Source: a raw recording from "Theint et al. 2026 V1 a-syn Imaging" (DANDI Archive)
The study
Lewy body dementias involve alpha-synuclein aggregates in cortical neurons and impaired visual perception. The authors injected primary visual cortex (V1) of Thy1-jRGECO1a mice with alpha-synuclein pre-formed fibrils, which seed aggregates, or a control solution, and imaged the mice awake through a cranial window over the following months, with a black screen or drifting gratings.

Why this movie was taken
It is one of many recordings of V1 activity, here without a visual stimulus (black screen), 4 months after injection, in head-fixed mouse 598, upper layers. The file does not say which injection it got. Two-photon imaging of jRGECO1a, a red calcium indicator that brightens in neurons and their processes when they fire; aggregates are not reported. Left: fluorescence, fixed contrast. Right: same field, dF/F against each pixel's 30th percentile in this clip, black 0% to white +62%, smoothed; faint flickering grain is photon noise. 150 frames, 0.4 s apart (4 raw frames averaged, 10 Hz), a 59.6 s excerpt of a longer recording. Pixels 1.1 µm, each panel about 410 µm wide. Frames rigidly aligned; motion in depth and bleaching uncorrected. Brief events are blurred by averaging; steady brightness does not show on the right.

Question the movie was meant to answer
Which neurons and processes are active without visual stimulation, how often, and are they active together or separately?

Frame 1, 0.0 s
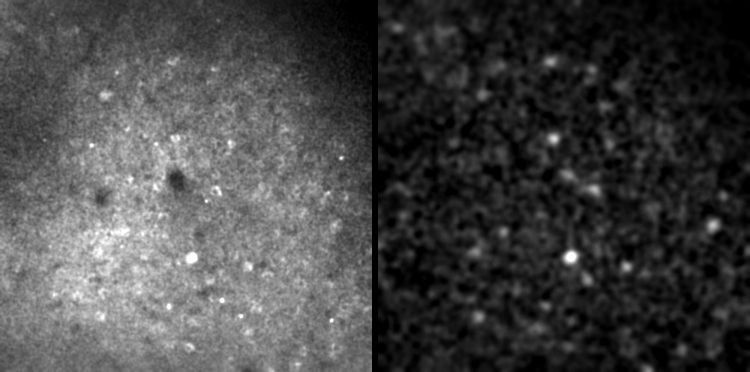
This is the upper cortex of an awake mouse's V1, where Thy1-driven jRGECO1a labels mainly excitatory projection neurons among their tangled dendrites and axons. Each spike opens voltage-gated calcium channels; calcium binds the indicator and is then buffered and pumped out within a few hundred milliseconds, so a soma's brightness reports recent firing, with bursts summing. Without a visual stimulus, drive comes from recurrent cortical input, ongoing thalamic activity and behavioural state. The recording asks which cells fire under these conditions, and whether they fire together. Alpha-synuclein seeding could alter that pattern, but this mouse's injection is unknown and aggregates cannot be identified here.

The movie opens during broad but mild activity. One neuron, about 12 µm across and below the field's centre, is far above its own baseline, probably after a burst; a faint thin streak leading from it may be a dendrite. A handful of scattered soma-sized spots are moderately raised. The neuropil between them is raised too, by roughly 7 to 13% across the whole field, so many axons and dendrites are probably active at once. Several tiny bright puncta have no dF/F counterpart. They may be jRGECO1a accumulated in lysosomes, which responds poorly to calcium in V1 neurons [PMC4846379], or lipofuscin. The dark round gaps are probably blood vessels, which lack indicator. One frame cannot say whether these cells are rising or decaying.

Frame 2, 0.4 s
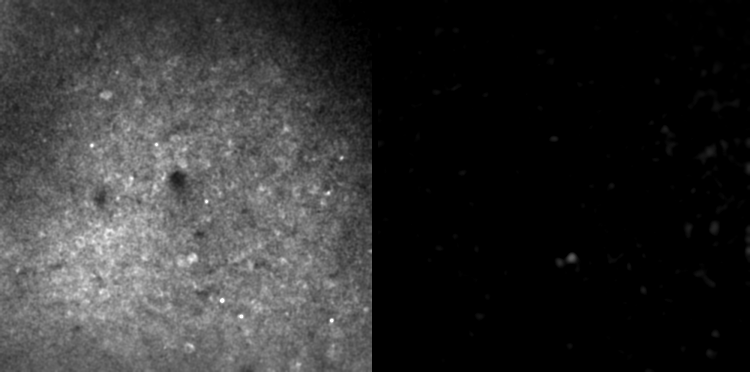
The network falls quiet together: nearly all the moderately raised somata fade and the neuropil drops from about 9% above baseline to about 6% below it within 0.4 s. The drop is similar across the field, as expected if a shared input to many axons and dendrites ends. In mouse V1, neuropil signal pools axons and dendrites and its stimulus-independent swings are coherent over at least 200 µm [PMC5519560]. The speed needs no other cause: in Thy1-jRGECO1a mice the signal in V1 somata halves in about 110 to 180 ms after a visual response [PMC6181368], so a burst can largely clear within one frame here.

A shift of the tissue in depth is the obvious rival, but the calcium-insensitive puncta keep their brightness and the resting pattern of cells and fibres between them is unchanged, so the plane probably held still. Nor did the light simply dim, since the puncta would have dimmed too.

The brightest neuron is still raised but at about half its earlier level, a course that fits a burst followed by calcium clearance. A spot touching its side is weakly visible and may be a neighbouring soma or a process. What ended the shared drive cannot be seen; behavioural state was not recorded in these frames.

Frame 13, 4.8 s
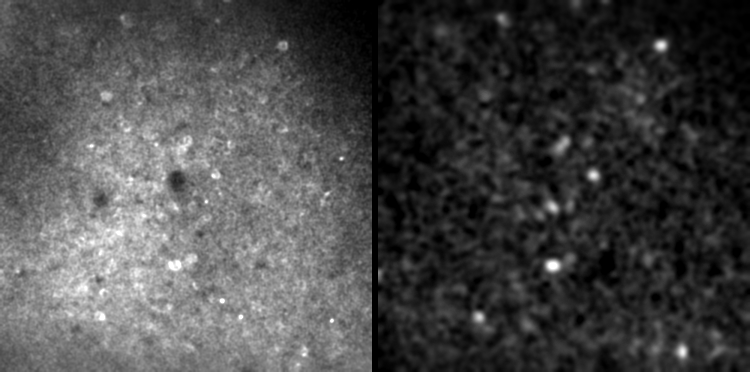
Many neurons and their neuropil are now raised together again, probably by renewed shared input. At 4.8 s about eight scattered somata stand out, several as rings around dark, indicator-poor nuclei, and the neuropil averages about 10% above baseline. The puncta and the resting tissue pattern have not changed, so the cells are more likely to be firing than entering the plane.

The soma toward the upper right gives the clearest single-cell build-up. It is faint at 3.2 s, clear at 4.0 s and brighter at 4.8 s, rising over five successive frames, as calcium would accumulate during sustained spiking. It begins before the wider rise, so its own drive started earlier.

The neuron brightest at 0.0 s is near baseline at 0.8 s, raised again from 1.2 to 2.0 s, and raised once more at 3.2 s, which fits a series of short bursts. A soma about 25 µm beside it stays at baseline throughout and then jumps at 4.4 s to become the brightest at 4.8 s. These neighbours therefore do not peak together: even within a wider episode, each cell keeps its own timing.

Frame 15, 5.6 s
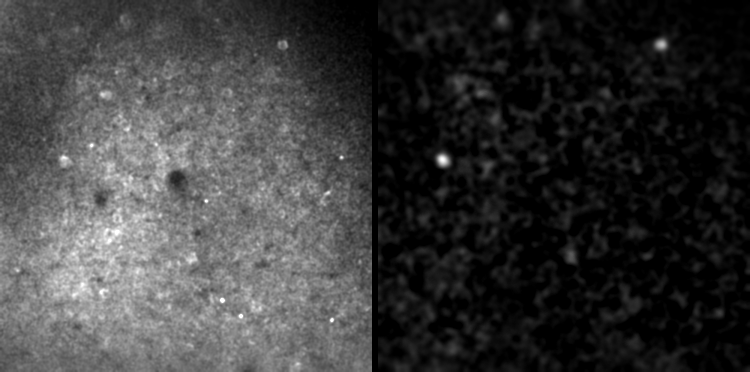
The wider episode ends within two frames, leaving a few neurons that follow their own courses. Most somata raised at 4.8 s are weak or gone by 5.2 s and neuropil dF/F falls stepwise through 5.6 s, as expected when shared drive stops and this fast indicator clears. The puncta and resting tissue pattern are unchanged, so loss of focus is not needed to explain it.

The two neighbours alternate: the soma that led at 4.8 s falls to under half at 5.2 s and to baseline at 5.6 s, while the neuron brightest at 0.0 s peaks at 5.2 s and fades by 5.6 s. Each decline is about what one burst followed by clearance would give, so brief separate bursts fit.

The upper-right neuron stays strongly raised as a ring to 5.6 s, dimming only slightly. With an indicator this fast, a signal that lasts so long needs continued spiking rather than slow decay. A soma near the left edge goes from undetected to faint to strongly raised by 5.6 s, after the neuropil has begun to fall, so it is probably firing on its own.

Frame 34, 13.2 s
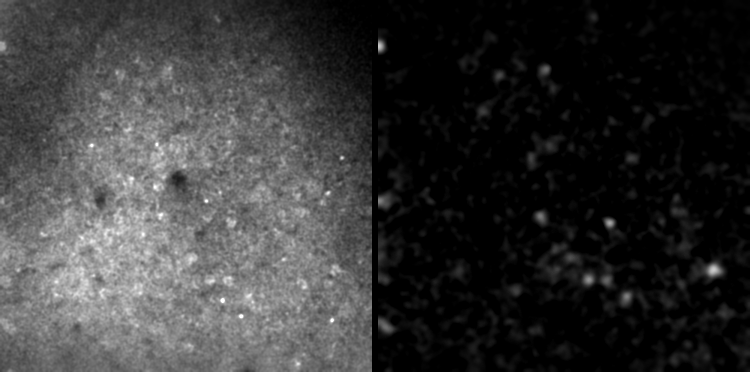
Different neurons take turns here, with two episodes of wider activation that may include shared input. The left-edge soma is near baseline by 6.8 s, and the upper-right neuron declines more slowly, still weakly raised at 7.2 s and at baseline by 8.0 s, the end of about 4 s of sustained firing. By 9.6 s a soma beside the large vessel is the brightest, probably after a burst, with several weaker somata and neuropil raised mainly in the upper field. By 10.8 s all of these have faded, while the neuron brightest at 0.0 s has returned. At 11.2 s the field is nearly empty.

At 12.0 s a new set of about nine somata rises with the neuropil, led by one at the lower right. The neuropil falls back by 12.4 s, but several somata, including the leader, stay raised. The leader declines from its peak to about half over 1.2 s, with a small rebound at 12.8 s, so it probably kept spiking after the shared episode ended.

The wider rises therefore recruit different somata each time, and the cells then follow their own courses. Shared input is the simpler reading of the joint onset at 12.0 s, though the resting pattern changes a little in that one frame and a slight focus change is not excluded.

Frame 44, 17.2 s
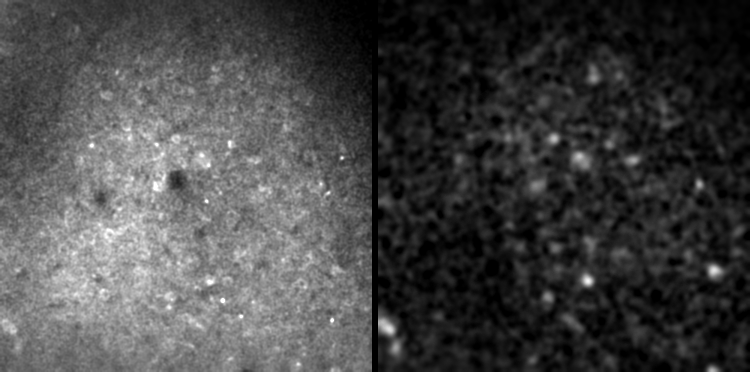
The neurons fire mostly in turn here, until a wider rise at 17.2 s. A lower-right soma brightens as a clear ring at 14.0 s, dims by 14.4 s and is at baseline by 15.2 s, as expected when calcium enters during a brief burst and is then cleared. An upper soma instead peaks at 14.4 s and an upper-left one at 14.8 s, so the three do not peak together.

A soma below the field's centre now becomes the most persistent cell. It lies about 33 µm from the neuron brightest at 0.0 s and is a different cell. It is strong from 14.8 to 15.6 s, at half that level at 16.0 s, strong again at 16.4 s and still raised at 17.2 s. With calcium clearing in well under a second, this needs repeated bursts. The far-right neuron that led at 12.0 s is near baseline at 14.0 s, moderately raised from about 15.2 s and bright again at 17.2 s, a second bout after seconds of quiet.

At 17.2 s several somata around the large vessel and two near the lower-left edge are raised along with neuropil across the whole field. The puncta and resting pattern hold, so shared input is the better reading. A short oblique streak, visible at 15.2 and 17.2 s, may be an active dendrite.

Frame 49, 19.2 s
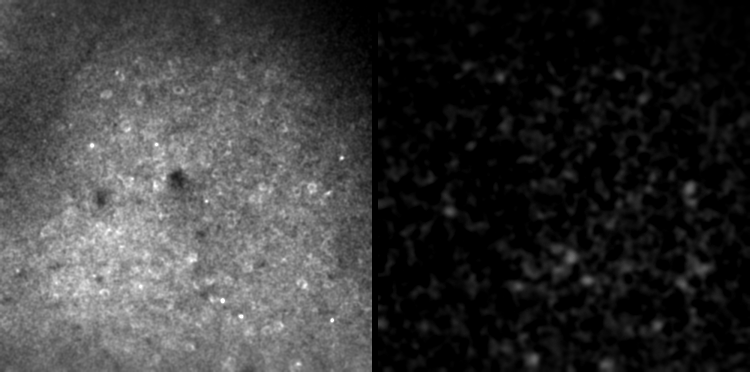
The wider activity of 17.2 s subsides quickly and the cortex reaches 19.2 s with few detectable calcium signals. Most somata around the large vessel fall to near baseline by 17.6 s and the neuropil drops to about half. jRGECO1a in these mice can clear that fast, and the puncta and resting pattern do not change, so the brevity does not argue against shared input: the shared drive was probably just short.

Some cells then fire in turn. The soma below centre declines over 17.6 and 18.0 s, becomes the brightest at 18.4 s and is weak at 18.8 s, which looks like one more burst and its clearance. One of the lower-left-edge somata is instead strongest at 18.0 s and fades over the next three frames, so these cells are out of step. A soma beside the large vessel is weakly raised from 18.0 to 18.8 s, and an upper soma peaks at 18.4 s.

At 19.2 s several somata are sharp rings with little dF/F. They are in focus and near baseline, so this is a real lull for them rather than a loss of the plane. Quiet cells with little resting fluorescence would not be visible at all, so the lull cannot be counted cell by cell.

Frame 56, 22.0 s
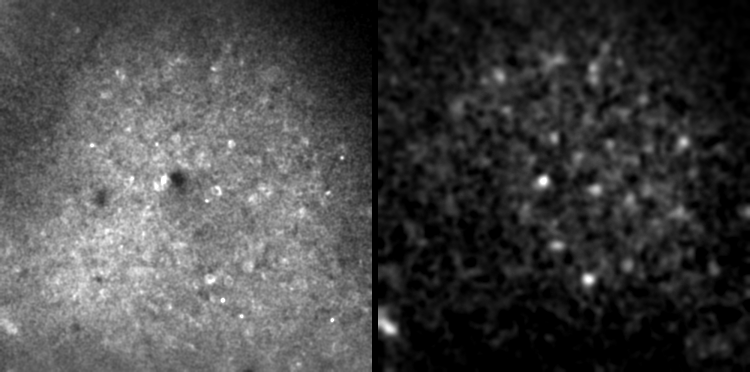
Neurons again take turns here, over neuropil that has risen since the lull at 19.2 s. A soma just above the large vessel starts at 20.0 s, peaks at 20.4 s, is still strong at 20.8 s and has fallen by more than half at 21.2 s, then lingers weakly, as calcium entry and clearance would look. The soma below centre jumps from baseline at 20.4 s as well and follows the same course, although the two lie about 160 µm apart. One shared onset could be coincidence, or input common to both.

The soma below centre is nearly lost by 21.6 s and bursts again at 22.0 s. An upper soma is bright at 21.2 and 21.6 s and gone at 22.0 s, which this fast indicator allows once spiking stops. A soma touching the large vessel's edge then becomes brightest as several others rise. Cells at the lower-left edge brighten from 21.2 s, suggesting separate firing.

At 22.0 s neuropil is raised by 10 to 15% in the upper and 7 to 12% in the central field but by only 3 to 4% at the bottom. The axons and dendrites driving this rise are therefore probably concentrated in part of the field. The resting pattern differs slightly in this frame, so a small uneven focus change is a weaker alternative.

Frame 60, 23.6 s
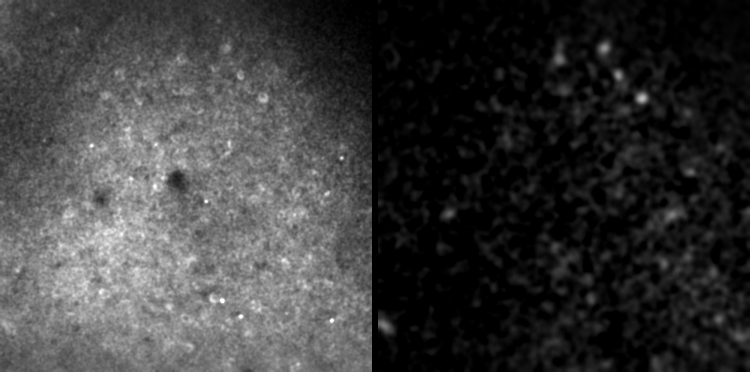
Active neurons give way to a small upper-right group as the wider episode of 22.0 s subsides. By 22.4 s the soma at the large vessel's edge and the soma below centre have dropped sharply, while the neuropil stays high for one more frame. Somata and neuropil falling at different times argues against one focus change and for the cells' own bursts ending. One lower-left-edge cell fades more gradually, over 22.4 and 22.8 s.

The soma above the large vessel is weakly raised at 22.8 s, bright at 23.2 s and near baseline at 23.6 s, a brief burst seconds after its last one at 20.4 s. An upper-right neuron is bright at 22.4 s, weak at 22.8 s, and bright again at 23.2 and 23.6 s, so it fires in at least two bouts. A second upper-right soma, tens of micrometres from it, jumps at 23.2 s and declines at 23.6 s, with a weaker one between them. Local shared input to this group is possible, since they are raised together at 23.2 s while the surrounding neuropil falls.

By 23.6 s neuropil is low across the upper left and slightly raised at the lower right, nearly reversing the pattern at 22.0 s. With puncta and resting structure steady, this looks like active processes being recruited in different parts of the field.

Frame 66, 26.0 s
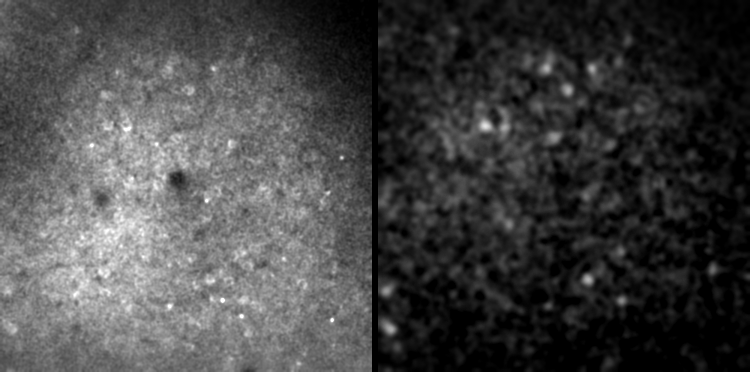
V1 passes through a quiet spell with only a few separately raised cells, then several neurons and the upper-left neuropil rise together at 26.0 s. The upper-right group fades over 24.0 and 24.4 s. One member halves in each frame and another falls somewhat faster, both compatible with calcium clearance in this indicator, so the repeated firing suggested there still stands.

The soma below the field's centre is weakly raised from 24.4 s, slightly stronger at 25.2 s, weaker at 25.6 s and stronger again at 26.0 s, so low, intermittent firing is plausible. A bottom-edge soma jumps at 25.2 s and is down by more than half at 25.6 s, probably a short burst, while a soma by the smaller vessel is raised mainly at 25.2 s.

At 26.0 s an upper-left soma becomes brightest beside a raised ring, with several upper somata joining. Neuropil is 11 to 13% above baseline across the upper field and upper left but only about 1% at the lower right, so the shared drive, if that is the cause, reaches part of the field. The puncta keep their brightness. The resting pattern is slightly altered in this one frame, so a small focus change may add to it.

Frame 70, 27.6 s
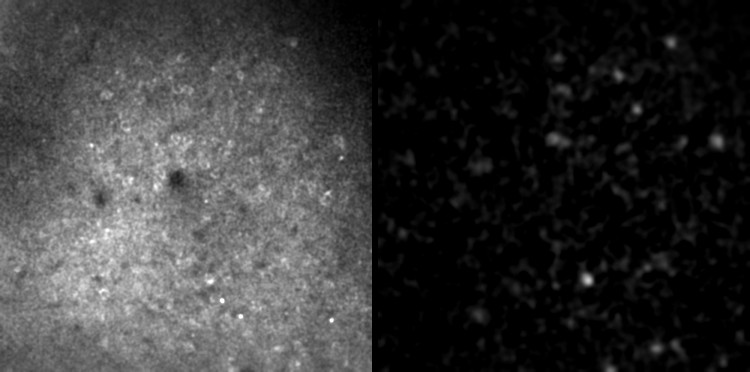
The wider rise at 26.0 s breaks up into single cells that are active in turn, and the neuropil falls stepwise to near baseline by 27.6 s. The upper-left soma declines at 26.4 s and is at baseline by 26.8 s. As it fades, the soma just above the large vessel is raised at 26.4 s and halves by 26.8 s.

Two other neurons follow courses that fit short bursts and calcium clearance. A soma at the large vessel's edge is weakly raised from 26.4 to 27.2 s. Another near the bottom is faint at 26.4 s, peaks at 26.8 s, weakens by 27.2 s and is near baseline by 27.6 s. Their peaks do not coincide, which favours separate firing.

A soma to the right of centre is strongly raised only at 27.2 s, near baseline 0.4 s before and after. That is short but possible for one brief burst in this indicator. The soma below centre, near baseline at 26.8 and 27.2 s, bursts again at 27.6 s. The puncta and resting tissue pattern are unchanged at 27.6 s, so the low neuropil is probably a real reduction in axonal and dendritic activity, during which one cell still fires.

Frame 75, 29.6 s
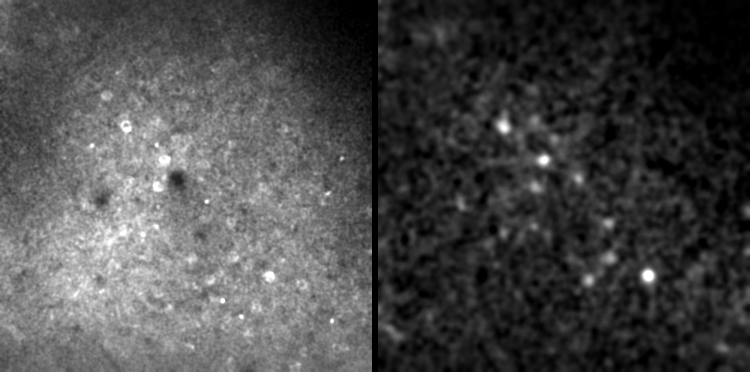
V1 gives a very clear single-cell event, then several neurons brighten with the neuropil. From near quiet at 28.0 s, a soma below and to the right of the large vessel becomes strongly raised by 28.4 s, holds the same level through 29.2 s and has fallen by more than half at 29.6 s. Because this indicator clears so fast, the plateau needs continued spiking for about a second, and the final drop is what clearance alone would give. It stays bright while other somata come and go and most neuropil is low, so this neuron is firing separately.

The soma above the large vessel rises modestly at 28.8 and 29.2 s, before the wider event. At 29.6 s an upper-left ring, somata beside the large vessel and a very bright lower-right soma rise within 0.4 s, with neuropil raised by 6 to 14% across the field. The vessel gaps and resting tissue pattern barely change, so shared input to many neurons is more plausible than a shift of the plane. A faint streak from one soma near the vessel may be its dendrite. Only a few somata are recruited against so broad a neuropil rise, suggesting that much of the input stays below the threshold for bursting, or that the signal comes largely from axons.

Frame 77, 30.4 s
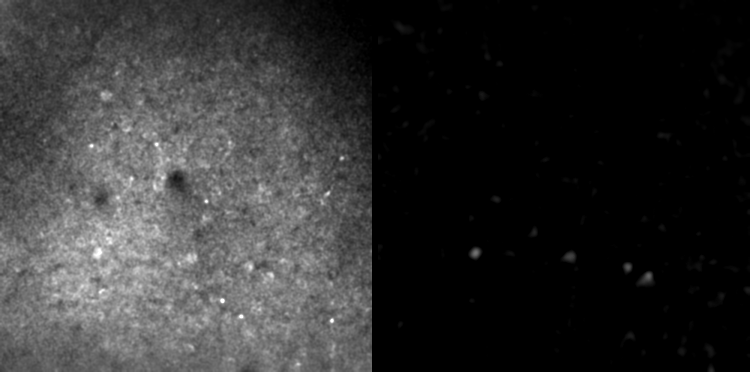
The broad activity of 29.6 s collapses in two steps over 0.8 s. Most of the recruited somata, including the upper-left ring and those beside the large vessel, fade by 30.0 s. The neuropil is still raised at 30.0 s, at roughly half its peak, and drops below baseline only at 30.4 s. Somata leaving before the neuropil would not be expected from one movement of the plane. The calcium-insensitive puncta keep their brightness, so shared drive ending, with calcium then cleared, is the better reading, and shared input at 29.6 s remains plausible.

The lower-right soma dims only modestly by 30.0 s and falls to about half of that by 30.4 s, so it probably fired a little longer than the others.

By 30.4 s almost the whole neuropil lies 4 to 7% below its usual baseline, evenly across the field. Reduced axonal and synaptic activity across the whole imaged area fits this; it resembles the quiet moment at 0.4 s. A lower-left soma goes against the trend, weakly raised at 30.0 s and the clearest cell at 30.4 s, so single neurons can still fire during such a lull.

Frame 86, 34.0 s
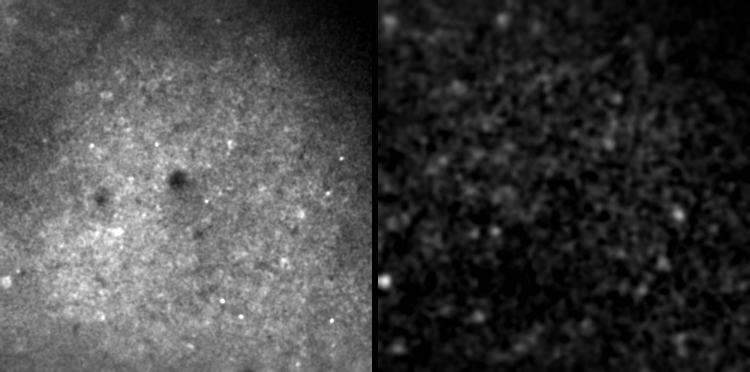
V1 is in its longest lull so far: neuropil stays below baseline from 30.4 to 31.6 s and, after a partial recovery at 32.0 s, reaches its lowest level at 32.8 s, 10 to 12% down everywhere. The puncta keep their brightness, so neither dimmer light nor a lost plane explains this; axons and dendrites across the field probably went quiet together. A change in arousal or movement could do it, but neither was recorded here.

A few neurons still fire within the lull. The lower-left soma of 30.4 s is at baseline by 30.8 s, a brief burst. A soma near it is raised from 30.8 to 31.6 s, then fades by 32.4 s.

A soma below and left of the large vessel is faint at 31.2 s, clear at 31.6 s, undetected at 32.8 s, strong at 33.6 s and weaker at 34.0 s, while an upper-left soma also vanishes at 32.8 s and returns at 33.6 s. These two largely follow the neuropil, so they may take part in the shared swing.

Activity then rebuilds: by 34.0 s neuropil is about 10% up in the upper field and 4 to 6% up in the lower field. A left-edge soma jumps to become the brightest within 0.4 s as a far-right soma appears, both probably firing.

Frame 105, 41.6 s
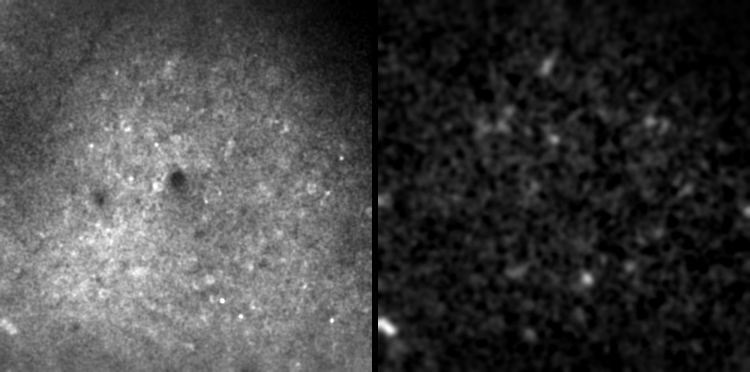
A wider activation at 34.4 s opens this stretch: about ten somata, mostly toward the lower right, rise with neuropil 6 to 16% above baseline. The plane then really does move. From 34.8 to 35.6 s and again briefly at 38.4 s the calcium-insensitive puncta dim by up to about a fifth and the resting tissue pattern changes, so which cells are raised in those frames is uncertain. The very bright lower-right soma of 35.2 to 36.0 s was already raised at 34.4 s, so it was probably firing, but its amplitude is insecure.

An upper pair about 20 µm apart gives a clear case of successive firing. The first is raised from 36.4 to 37.6 s with a peak at 37.2 s, even as nearly all other somata and the neuropil fall at 37.6 s. It is back at baseline from 38.4 to 38.8 s and fires again at 39.2 and 39.6 s. Its neighbour rises over 39.2 and 39.6 s and stays high to 40.8 s, fading by 41.6 s. Both are bright at 39.6 s, so this is not one plane exchanged for another. Plateaus this long need continued spiking. A weak oblique streak at 41.6 s may be the neighbour's dendrite.

An upper-left soma bursts at 38.8 s and halves over the next two frames. At 41.6 s the neuropil is raised again, with the lower-left-edge signal strong.

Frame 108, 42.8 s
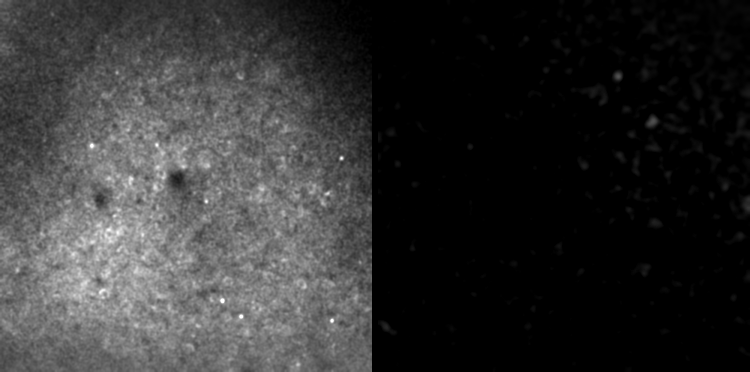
The activity of 41.6 s ebbs over three frames to another near-empty field, although the lull is shallower than the one at 32.8 s. By 42.8 s the neuropil averages 3 to 4% below baseline, against about 11% at 32.8 s. The puncta and resting tissue pattern are unchanged, so this is probably a real fall in axonal and dendritic activity rather than a shift of the plane.

At 42.0 s a different set of neurons is briefly raised: three above and to the right of the large vessel, several below centre and a brighter one toward the right. They rise as the neuropil begins to fall. By 42.4 s nearly all are at baseline, a decline that this fast indicator allows after a short burst. Their joint onset suggests shared input, but it is a single event.

The lower-left-edge signal declines more slowly, losing about a quarter to a half of its height in each frame from 41.6 to 42.8 s. That is slower than clearance alone and probably includes some continued spiking.

At 42.8 s only the neuropil toward the upper right remains slightly above baseline, where one soma is beginning to rise. Activity is therefore not extinguished everywhere at once.

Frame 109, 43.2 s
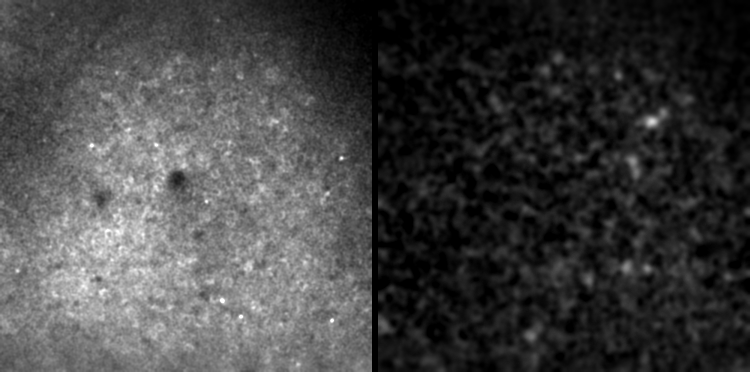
V1's axons and dendrites become active again within 0.4 s, with neuropil going from below baseline to about 4 to 11% above it, most strongly on the right. Calcium indicators rise faster than they decay, so renewed shared input can lift the neuropil this quickly. The puncta and resting tissue pattern are stable across the change, which supports the reading of 42.8 s as a true, short lull.

An upper-right soma is the clearest spiking cell. It was already weakly raised when the field was nearly empty and now becomes the brightest, brightening in the fluorescence too, with a small raised spot touching it. Its firing began before the wider recovery, so it was not simply carried along by it. An elongated signal below it, two neighbouring small spots toward the lower right and another near the bottom rise more modestly. These could be separate cells or processes starting to fire. Their joint appearance with the neuropil fits shared input, but one frame cannot show whether they belong together.

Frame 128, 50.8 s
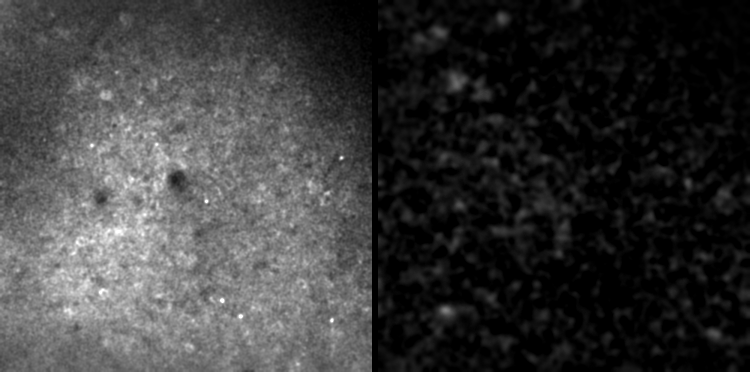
V1's activity passes through different small sets of neurons here, interrupted at 46.0 s by its broadest neuropil rise so far. The upper-right soma of 43.2 s declines at 43.6 s and is at baseline by 44.0 s, a brief burst. The soma below centre fires at 44.0 s and again at 45.2 and 45.6 s, when it is the brightest. The lower-left-edge signal returns strongly at 44.8 s and stays raised to 46.0 s, which favours renewed firing there.

At 46.0 s neuropil jumps to 9 to 18% above baseline everywhere and is back near 4% by 46.4 s. Only one new soma, at the lower right, rises strongly above its surroundings, so this is mainly a brief synchronous event in axons and dendrites. The puncta brighten slightly too, so part of it may be a whole-field change in brightness, but far less than the wide rise would need on its own.

By 47.2 s these cells are quiet, with right-hand neuropil slightly below baseline. A lower-left pair leads at 48.4 s with broadly raised neuropil, and an upper-left soma leads at 49.6 s after several short returns since 46.4 s. At 50.8 s only weak signals remain, mainly one lower-left soma and an upper-left group. One member of that group has stayed modestly raised since 47.2 s, suggesting repeated spiking.

